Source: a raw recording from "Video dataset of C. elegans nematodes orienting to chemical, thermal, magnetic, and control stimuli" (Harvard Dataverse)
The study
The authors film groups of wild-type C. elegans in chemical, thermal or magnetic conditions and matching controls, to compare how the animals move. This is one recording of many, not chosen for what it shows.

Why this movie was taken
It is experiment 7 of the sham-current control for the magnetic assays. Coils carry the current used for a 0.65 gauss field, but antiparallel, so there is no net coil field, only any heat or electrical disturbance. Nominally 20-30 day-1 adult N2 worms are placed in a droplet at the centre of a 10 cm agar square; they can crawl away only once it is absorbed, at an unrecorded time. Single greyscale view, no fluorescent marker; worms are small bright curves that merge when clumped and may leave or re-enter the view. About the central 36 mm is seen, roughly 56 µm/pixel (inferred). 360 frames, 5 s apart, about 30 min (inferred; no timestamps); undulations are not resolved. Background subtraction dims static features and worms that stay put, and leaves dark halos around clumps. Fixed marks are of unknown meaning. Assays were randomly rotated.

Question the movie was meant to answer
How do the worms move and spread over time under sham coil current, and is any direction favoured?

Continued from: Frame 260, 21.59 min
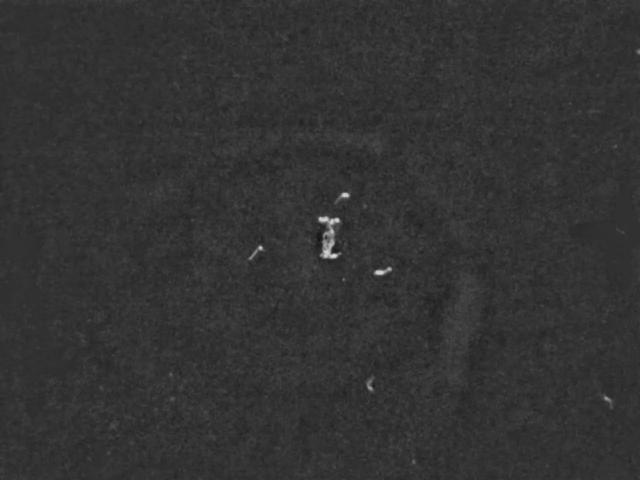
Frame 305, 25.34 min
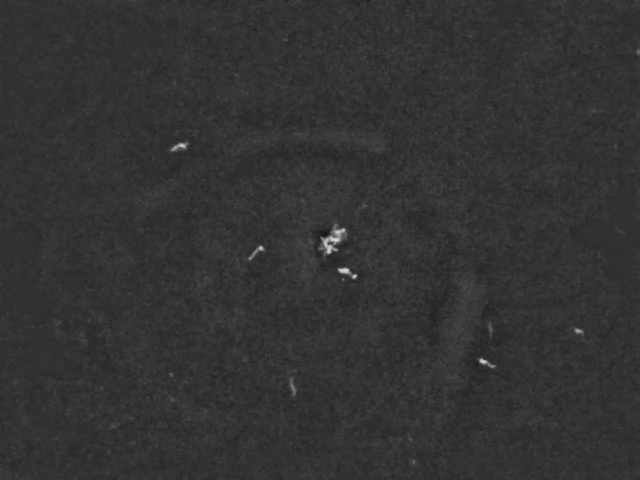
Release edges ahead of return, and the exits go several ways. By 22.84 min three worms are out on the paused worm's side: two keep going and are lost near different edges by about 23.6 and 24.1 min, while the third comes back beside the group. Another, which had been beside the group, runs out on the opposite side and is lost after 23.50 min. By 24.67 min two more are clear on that opposite side and continue outward, and two others lie between the core and the paused worm. The core packs smallest then, but by 25.34 min it is again about 2 mm across, with bent bodies around gaps. Local search, contact or leftover liquid could still hold those that stay.

One worm, if the same throughout, lingers far out from 23.50 to 24.09 min, runs about 5–6 mm sideways, then comes back about 6 mm at roughly 0.16 mm/s, as mixed turning and running would produce.

The paused worm has kept its straight body and sharply bent end since about 19.3 min. It does not respond visibly when a neighbour passes within about 0.3 mm near 22.6 min, which fits deep quiescence or injury. Six other worms are clear, three of them on its far side, too few to show a shared heading.

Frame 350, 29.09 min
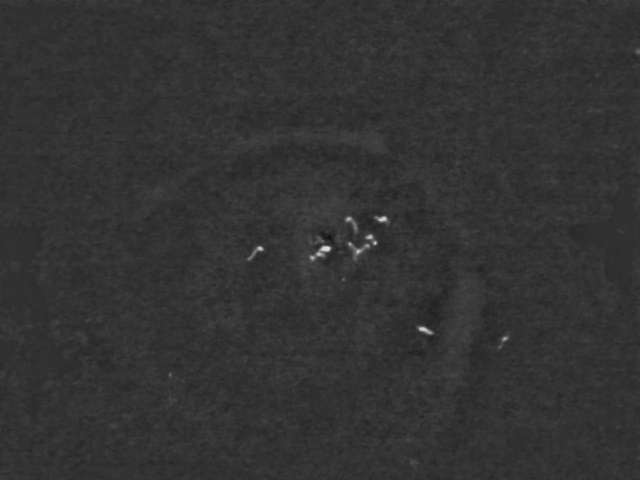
The release group has split rather than just loosening: by 29.09 min only about three bodies remain in the core, and a loose string of roughly six lies 2–4 mm off on the side away from the paused worm. It had first cycled through packing at 26.59 min, scattering at 27.17 min and a ring at 27.84 min, then partly regathered by 28.50 min. With clear agar between the two parts, a single droplet no longer holds them all. Contact or a thin film could still link the touching bodies, and some may yet return.

Free worms still reorient. One runs about 5 mm, coils at 26.59 min, probably in an omega turn, then takes new headings and is lost from view by 28.50 min. Another probably runs outward at 0.17 mm/s, then sideways, while a third comes inward and stalls.

The paused worm stirs without travelling. From about 28.08 min its bent end unfolds and swings, and by 28.6 min it has bent again and gone still. The movement begins while its nearest neighbour is nearly 3 mm away, so it was not pushed. It is therefore alive and can bend one end, which fits intermittent quiescence or partial injury better than complete stillness. Most visible worms now lie opposite it, but a shared exit explains this as well as a common heading.

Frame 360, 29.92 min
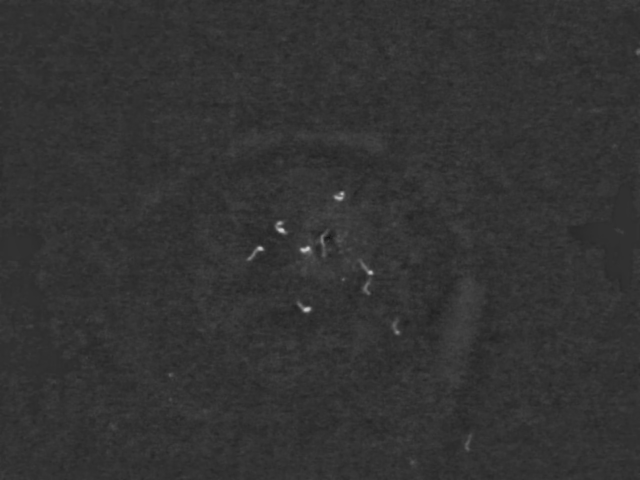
The release group has now come apart: by 29.92 min only one worm remains on the site and a compact one lies just beside it. The string breaks up by 29.34 min into separately crawling bodies, so any contact or liquid film joining them was weak. Two or three worms cut back past the site around 29.75 min, so local search continues, and earlier scatterings did regather.

The string's worms take different courses. One apparently arcs round to the paused worm's side and folds at 29.92 min, as another does on a neighbouring flank, both probably in omega turns. The inward runner meets an outbound worm at 29.50 min, and they probably pass each other. Farther out, one worm runs about 6 mm toward an edge at 0.12 mm/s.

The paused worm is still again, holding the posture it took after stirring near 28.6 min. The others now lie around the site, so the imbalance at 29.09 min was brief. No shared heading is evident under sham current, though worms lost from view leave a weak bias untested.

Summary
Each worm crawls by alternating dorsal and ventral muscle contractions, while command interneurons switch it between forward runs, reversals and turns. At 0.00 min most of the group formed a mass about 2 mm across, with three worms free. Worms left singly, but many came back, so the site exchanged animals with the surrounding agar for nearly 30 min. The group opened by 6.00 min, repacked by 6.42 min and kept cycling. Leftover liquid, contact or local search could each sustain this. Free worms mixed runs of about 0.1–0.24 mm/s with tight curls, probably omega turns, and doubling back. Some reached the edge and probably left view. Lasting exits were frequent in the first 7 min, sparse until about 16.5 min, then frequent again. From about 18 min the site drained: the area covered by worms within 2.5 mm of it fell by more than half by 29 min. After 29.09 min the group broke apart, and by 29.92 min one worm remained on the site with another just beside it. One worm nearby barely travelled from about 8 min onward, though it moved one end at intervals.

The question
The movie answers this partly. How the worms move is fairly clear: runs, turns and returns, with slow, reversible release from the site. No direction is consistently favoured. The early favoured side held about half of the worms 4–13 mm out during the first 10 min, but the opposite side held about 60% in the last 5 min. Twenty-five outward runs that could be followed past 7 mm pointed on all sides (mean vector length 0.17, not distinguishable from random). Losses from view were uneven between two equally distant opposite edges (14 against 4), but these include re-entries. A weak bias remains untested because few worms were free at once, identities were lost in clumps, worms left or re-entered view, and shared exits make their headings non-independent. Effects of coil heat or electrical disturbance cannot be judged without a no-current comparison.

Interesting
1. The group repeatedly opened and repacked (6.00–6.42, 8.17–8.83, 26.59–28.50 min). Steady drying alone does not explain this; contact, a persistent liquid film or local search might. Another sham recording also still held a group at the site at its end, so slow release is not peculiar to this one. I am confident of the cycling, not its cause. Imaging the liquid and releasing single worms alongside groups would separate these.

2. One worm stayed near the group without travelling, yet it was not inert. Its hooked end opened slowly from about 14.9 min, its body straightened between 18.58 and 18.92 min, and the same end moved again at 28.08–28.6 min, while a neighbour passing within about 0.3 mm near 22.6 min drew no visible response. No neighbour was seen touching it when it moved, so it moved itself. Intermittent quiescence or partial injury fits; whole-body sticking or death does not. I am confident of the movements, not of the cause. Higher-resolution filming, gentle touch and later recovery would help.

3. Worms often returned to the site even late (29.75 min), whereas in other work turning falls to a basal rate after roughly 15 min off food (PMC4358340), although only about half of individuals show one clear switch (PMC12310198). Late release could restart search, or food residue or worm-derived cues could attract them. I am unsure, as chance encounters may suffice. Tracking individuals from release, with washed worms and worm-conditioned or clean droplets, would test this.

